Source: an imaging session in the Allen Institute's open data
# A sag before and a surge after: inhibitory neurons in the visual cortex of a mouse that keeps winding down

This mouse hardly ran. It shuffled on its wheel, slowed over several minutes, stopped, and then abruptly started again. Six rousings from stillness occurred during 76 minutes of watching films, and they revealed a division among the inhibitory neurons of its primary visual cortex.

One group of cells, the smaller, stayed active while the mouse slowed and then sank in the last half minute before it stirred. The larger group had quietened earlier in the slowdown. It surged once movement began and subsided within a minute, although the mouse kept moving. The two groups lay intermingled in the same tissue, and they also favoured different scenes of a film. Inhibitory activity here had at least two components, one that held up until the lowest point of the animal's cycle and one that faded early and surged when the animal livened up.

## The circuit and the experiment

Inhibitory neurons control when and how strongly the excitatory cells of the cortex fire. Parvalbumin cells mainly inhibit cell bodies, somatostatin cells inhibit dendrites, and VIP cells mostly inhibit other inhibitory cells. Layer 1, just under the surface, has its own types, including neurogliaform cells, which spread slow inhibition over the tips of dendrites. All of this is known from other work, as is the sensitivity of these cells to arousal.

In this five-month-old female from the Allen Institute, inhibitory neurons of all types made the calcium indicator jGCaMP8s. A two-photon microscope followed 437 cell bodies about 9.5 times a second, in eight planes from 24 to 288 µm deep. The planes formed one column, 400 µm wide, through layers 1 and 2/3. The molecular type of each cell is unknown here.

The mouse had no task. It saw 49 minutes of film segments shown once each, interrupted midway by 20 showings of one 81-second film. The pictures were not available for this account. However, light from the screen leaked into the microscope, which left a record of screen brightness and fixed the true timing of the films. The cells' signals are given with this light, and the glow of the surrounding fibres (the neuropil), subtracted. Activity is a percentage above or below a cell's usual brightness, and changes are in percentage points.

Of the 437 cells, 274 had signals clear enough to sort by which other cells they rose and fell with during the once-shown films. They formed a majority of 197 and a minority of 77. During the repeated film, 93% of them kept the same company. The boundary was soft, so the groups may be two ends of a continuum.

## One group sinks before a rousing, the other surges after it

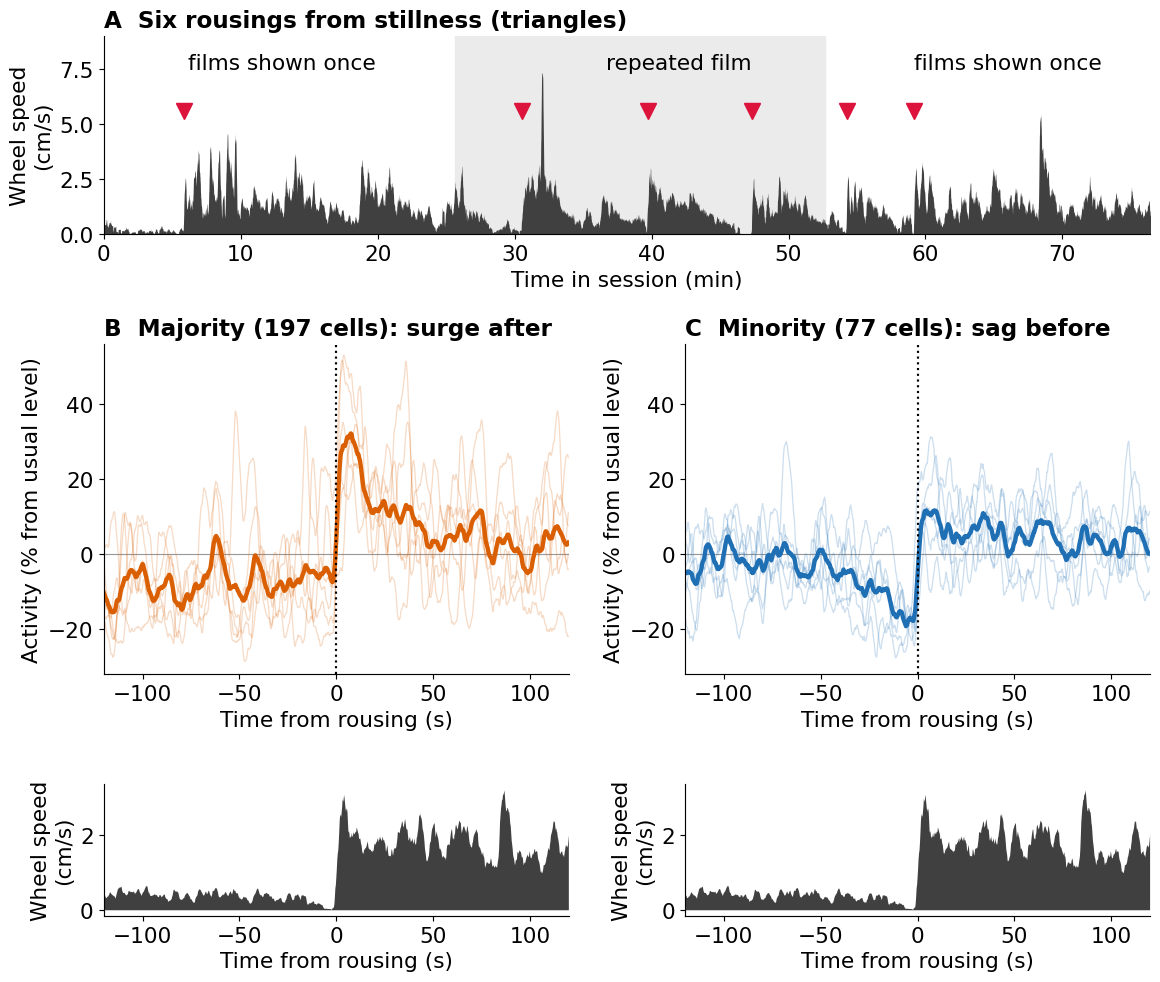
The mouse covered only 44 m and exceeded 5 cm/s about 1% of the time. At a rousing (triangles in panel A), wheel speed jumped from an average of 0.07 to 2.4 cm/s. The last five rousings came five to nine minutes apart. The three that fell in the repeated film came at different scenes, and movement was not locked to that film. Panels B and C show each rousing as a thin line and their average as a thick one.

The minority cells were near their usual level one to two minutes before a rousing. In the final ten seconds they were 17% below it. The fall measured 17 to 20 points before each of the last five rousings. The exception was the first, when the mouse had been nearly still for six minutes and the cells were already low. None of 20,000 sets of random moments produced as large an average fall. Among minority cells, 70% fell by more than ten points, against 16% of majority cells.

The majority had declined sooner. It was already 8% below its usual level one to two minutes beforehand, and on average it fell no further, although single events ranged from a 16-point fall to a 23-point rise.

A stopped wheel does not fully explain the minority's sag. Leaving aside the opening minutes, the minority sat 17% below its usual level when the mouse was still and within 40 seconds of rousing. At other still moments it sat only 7% below. Four of its five deepest troughs in the session were followed by a rousing within about 15 seconds. That was true of none of the majority's five deepest. The sag was an imperfect warning, however. Troughs nearly as deep passed without a rousing, and five weaker restarts, from slow movement, had no consistent sag.

After a rousing, the majority reached 29% above its usual level in the first ten seconds and then decayed, with a time constant of about 20 seconds, to 4% by the end of the first minute. The mouse was then still moving at three quarters of its initial speed. This overshoot appeared at all six rousings and averaged 26 points, of which 22 remained after allowing for wheel speed. Surges did not require a rousing: the largest of the session, to 50%, came when the mouse was already moving. The minority mostly just recovered. Its overshoot averaged 7 points and was absent at the last two rousings.

My guess is that the mouse was growing drowsy and then jerking awake, and that the minority loses its drive in the last stage of that descent. Without pupil or brain-wave measurements, sleep cannot be established. Other work shows that noradrenaline fibres in the cortex accompany rapid rises in arousal, while acetylcholine fibres stay active through longer ones (Reimer and colleagues, 2016). A brief signal of the first kind could produce the surge, and loss of the second could produce the sag.

## The majority grows more sensitive to movement as the session goes on

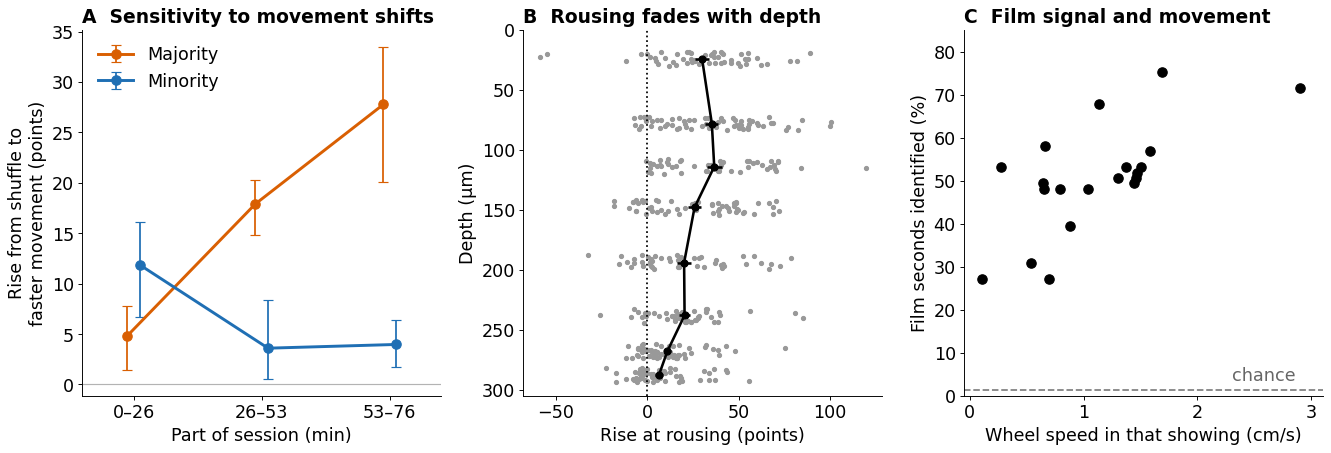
Both groups followed speeds that many studies would class as barely moving. From stillness to a shuffle of 0.5 to 1 cm/s, the minority rose 11 points and the majority 7. That difference came from the sag, for without the 40 seconds before each rousing both rose 7. From the shuffle to speeds above 2 cm/s, the minority added 7 points and the majority 17.

Unexpectedly, this second step was not a fixed property of the cells (panel A, with 95% intervals). In the first 26 minutes the minority was the more sensitive group, rising 12 points against the majority's 5. During the repeated film the order reversed, to 4 against 18, and in the last third it was 4 against 28. The majority's overshoot at rousing also grew, from about 14 points at the first two rousings to over 40 at the last two. Its growing sensitivity appeared alike in cells drifting into and out of focus, although the changing films may have contributed.

There is a precedent for arousal shifting the balance between inhibitory types. Alitto and Dan (2013) stimulated the source of the cortex's acetylcholine in anaesthetised mice. Mild cortical activation recruited parvalbumin cells through muscarinic receptors, whereas strong activation recruited VIP and layer 1 cells through nicotinic receptors and suppressed the parvalbumin cells. One guess is that, as this mouse tired, the same movement came with a larger swing in arousal, which favoured cells of the second kind.

## Rousing acts most strongly near the surface

Rousing reliably excited 226 of the 437 cells (52%) and suppressed only 11 (2.5%). The average rise was 33 points at depths of 24 to 78 µm, 27 points at 114 to 194 µm, and 11 points at 238 to 288 µm (panel B above, one dot per cell). The share of excited cells fell from 64% to 58% to 37%. The shallowest cells beat the deepest at every one of the six rousings. Two cells in the top plane went against their neighbours and dropped by about 50 points or more.

Deep cells are harder to see, and half of them were too weak or noisy to sort, which may exaggerate the gradient. Yet clearly recorded majority cells still rose only 22 points in the deep planes, against 37 to 40 above. The gradient also remained with the neuropil left in.

Movement of the brain is an unlikely cause. The focus crept about 10 µm during the session, brightening some cells and dimming others, most of them more than twofold. A similar shift at rousing would push these two sets in opposite directions. Both rose, by 21 and 25 points.

A likely explanation is a changing mix of cell types. Bugeon and colleagues (2022) found that inhibitory types favouring arousal send more of their axon into layer 1 than types favouring rest. The upper planes should be rich in VIP and layer 1 cells. If so, a rousing briefly shifts inhibition towards dendritic tips and towards other inhibitory cells.

## The film signal is clearer when the mouse moves a little

Most cells also followed the repeated film: 336 of 437 (77%) responded more consistently than chance allows. Each was a weak witness, with the film explaining a median of 8% of its fluctuations, largely because photon noise was high. In the cleaner cells the film explained about a quarter of the real fluctuation, at every depth.

Together the cells did much better. Their pattern on one showing, compared with the other 19, identified the exact second of the film 51% of the time, where guessing gives 1.2%. Success was 26% when the mouse was still, about 45% during slow shuffling and 67% above 2 cm/s. Showings with more movement were read more accurately (panel C above, rank correlation 0.63). From stillness to the fastest movement, the film response grew roughly 1.5- to twofold in both groups.

Running is known to strengthen visual responses, and these cells probably inherit part of the gain from the excitatory cells that drive them. What stands out is how little movement went with it. The figure for stillness rests on only 100 seconds, 61 of them from one showing, and drooping eyelids could have contributed.

## The two groups favour different scenes

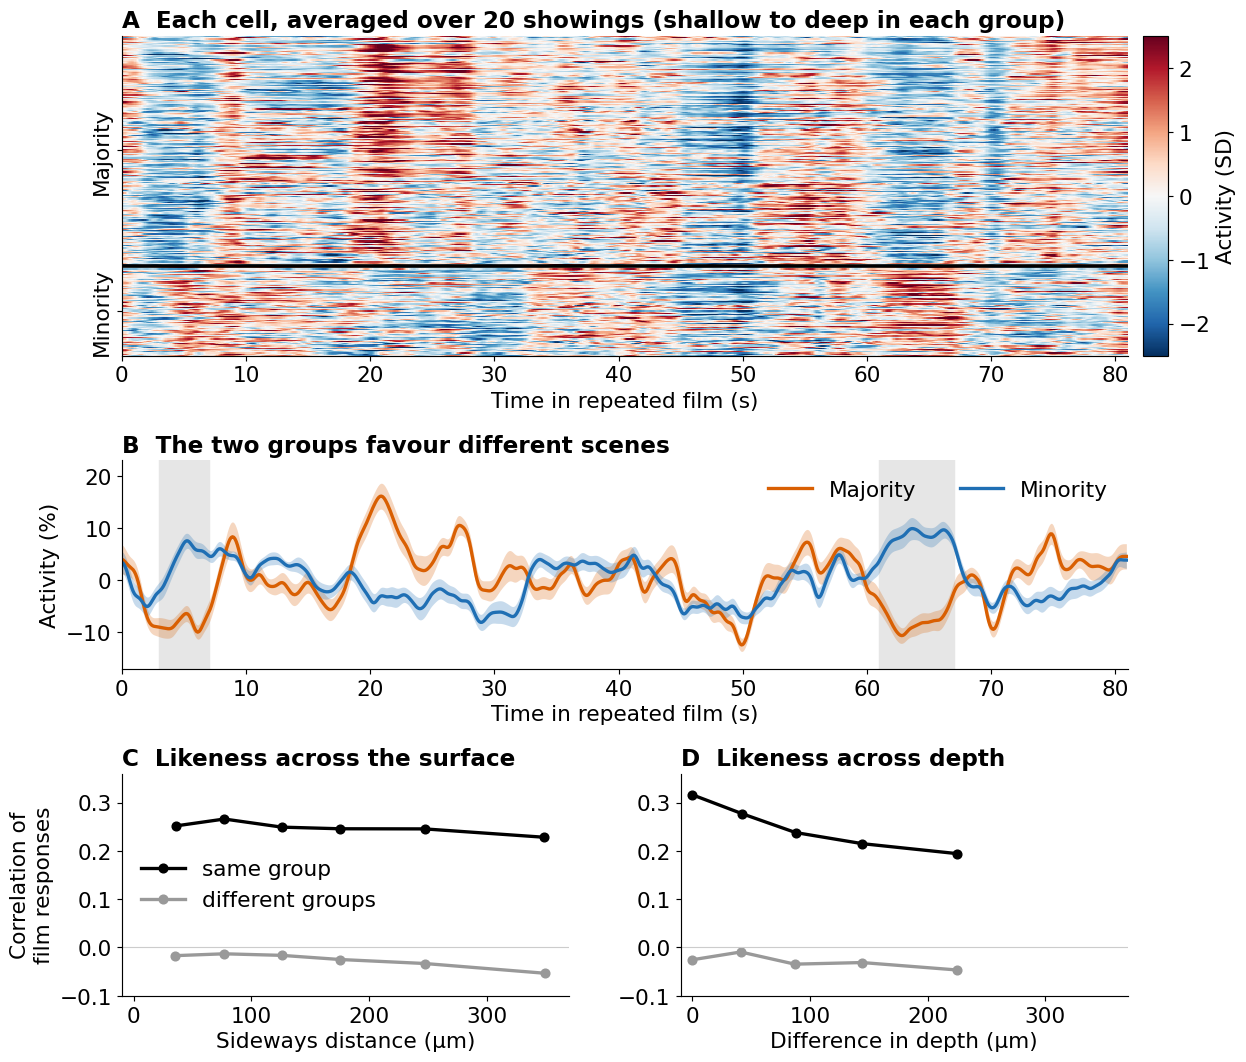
The groups were defined during other films, and their differences carried over to the repeated one (panels A and B). The majority peaked about 21 seconds in. Between 61 and 67 seconds, the clearest divergence, the minority rose 8 points above its average for the film while the majority fell 8 points below its own. The minority was up on 18 of 20 showings and the majority down on 19. A similar split occurred at 3 to 7 seconds. Both stretches are shaded in panel B.

It is tempting to see two populations inhibiting each other, but the evidence does not support a simple seesaw. Both groups fell together at 45 to 51 seconds. Over the whole film their average responses correlated at only −0.20, which is within chance, and at +0.07 with the neuropil left in. Their departures from the average on individual showings were positively correlated, at 0.32. This all but vanished after allowing for movement, as a shared arousal input would predict.

The groups therefore seem to share an input about the animal's state while drawing on different visual inputs, a difference that inhibition between them could still sharpen. Such differences are known between types. VIP and somatostatin cells prefer low and high contrast respectively (Millman and colleagues, 2020), and cells of the Sncg class are suppressed by gratings that excite most other inhibitory cells (Bugeon and colleagues, 2022).

The minority cannot be given one of these names. Its cell bodies were somewhat larger in cross-section, 147 against 124 µm². It made up 43% of sorted cells in the deep planes and 19 to 25% higher up, which would suit somatostatin or parvalbumin cells. But ten of its members lay only 24 µm down, where those types are essentially absent. It probably includes more than one type.

## Group and depth matter more than proximity

The groups formed no patches. A cell's nearest sorted neighbour belonged to its own group 59% of the time, exactly as expected from random mixing.

Two cells of the same group had film responses correlated at 0.25 when less than 50 µm apart sideways, and at 0.23 when more than 300 µm apart (panel C above). Cells of different groups were uncorrelated even when adjacent, at −0.02. Depth mattered more. Within a group, likeness fell from 0.32 in the same plane to 0.19 across more than 180 µm (panel D). That fall came mostly from the majority and remained after allowing for noise. The sideways decline was steeper with the neuropil left in, so its near-flatness is less secure than the difference between groups.

A cell thus resembled a distant member of its own group more than an adjacent member of the other. Inhibitory cells are known to pool many excitatory inputs, and some types are electrically coupled to their own kind. Either could produce interleaved networks that each carry a common signal across hundreds of micrometres.

## Cuts give a small, brief response at every depth

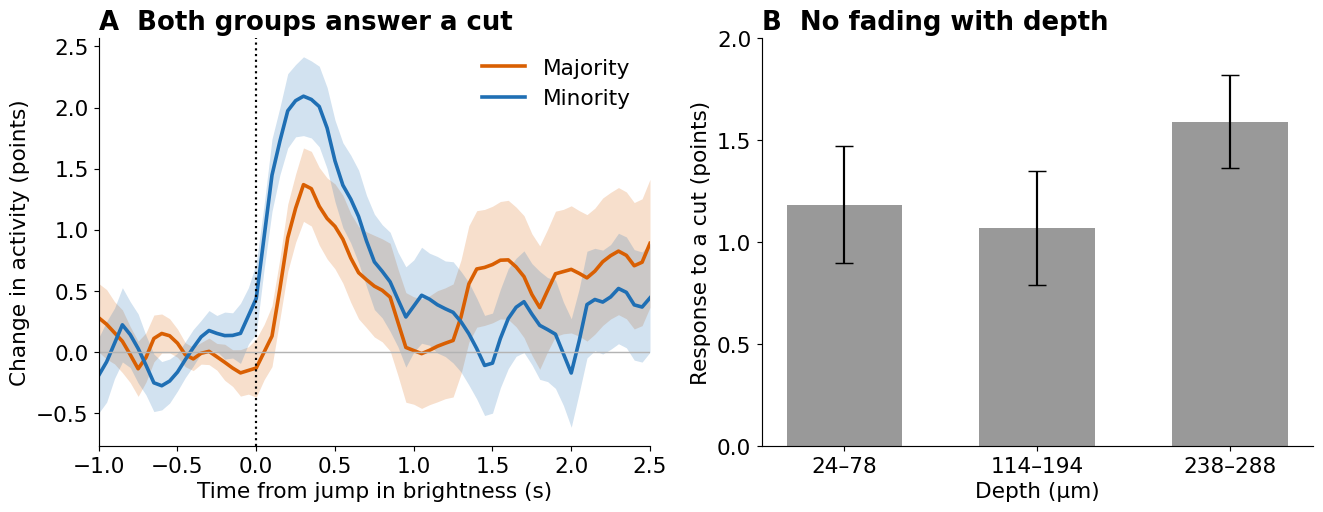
The once-shown films contained about 600 abrupt jumps in brightness, many of them presumably cuts between shots. Both groups answered with a rise of 1 to 2 points that peaked at about 0.3 seconds and was largely over by one second (panel A, with standard errors). Individually, about 70 cells rose reliably and about 10 fell. Brightenings and darkenings were equally common, so leftover screen light cancels in this average, although it prevents a comparison of the two.

Unlike rousing, cuts did not weaken with depth. Averaged over 0.2 to 0.6 seconds, the responses were 1.2, 1.1 and 1.6 points from top to bottom (panel B). The response was up to twice as large with the neuropil left in, but the population's 23-point rise at a rousing remained many times larger. A cut probably sends a brief volley through the whole local excitatory network, which most inhibitory types sample.

A jump within one second of another added nothing measurable (0.0 ± 0.6 points, mean and standard error), whereas one after more than five quiet seconds added 2.0 ± 0.3. The difference was no longer reliable after allowing for the fading tail of the earlier response, so it need not mean that the circuit adapts.

## Repetition and a change of footage alter little

The first showing of the repeated film was unremarkable, ranking seventh of 20 in average activity. When once-shown footage returned after 27 minutes of repeats, activity over the next minute changed by only 0.5 points. Ordinary minute-to-minute changes ranged from −8 to +10, so a small novelty response could have been missed, but nothing like a rousing occurred. Whether the mouse had seen these films on earlier days is unknown.

The pattern of responses did shift slowly. Consecutive showings correlated at 0.22, and showings ten or more apart at about 0.15. The minority's film response also weakened over the showings, while the majority's showed no clear trend. The creeping focus could produce such changes, so they are not evidence of learning. On this timescale the cells' overall level seems to depend much more on the animal's state than on how often it has just seen a film.

## What one session can say

These results come from one column in one mouse, and the central observation rests on six spontaneous events, picked out after viewing the recording. Calcium is a slow and indirect measure of firing, and no excitatory cells were recorded, so the effect of either group on its targets is unknown. The session does show that a single average of inhibitory activity would have merged two signals with different timing and different visual preferences. It also suggests a test. If the drowsiness reading is right, the minority's sag should coincide with a shrinking pupil and slow cortical waves, and should be missing when an alert mouse merely pauses.

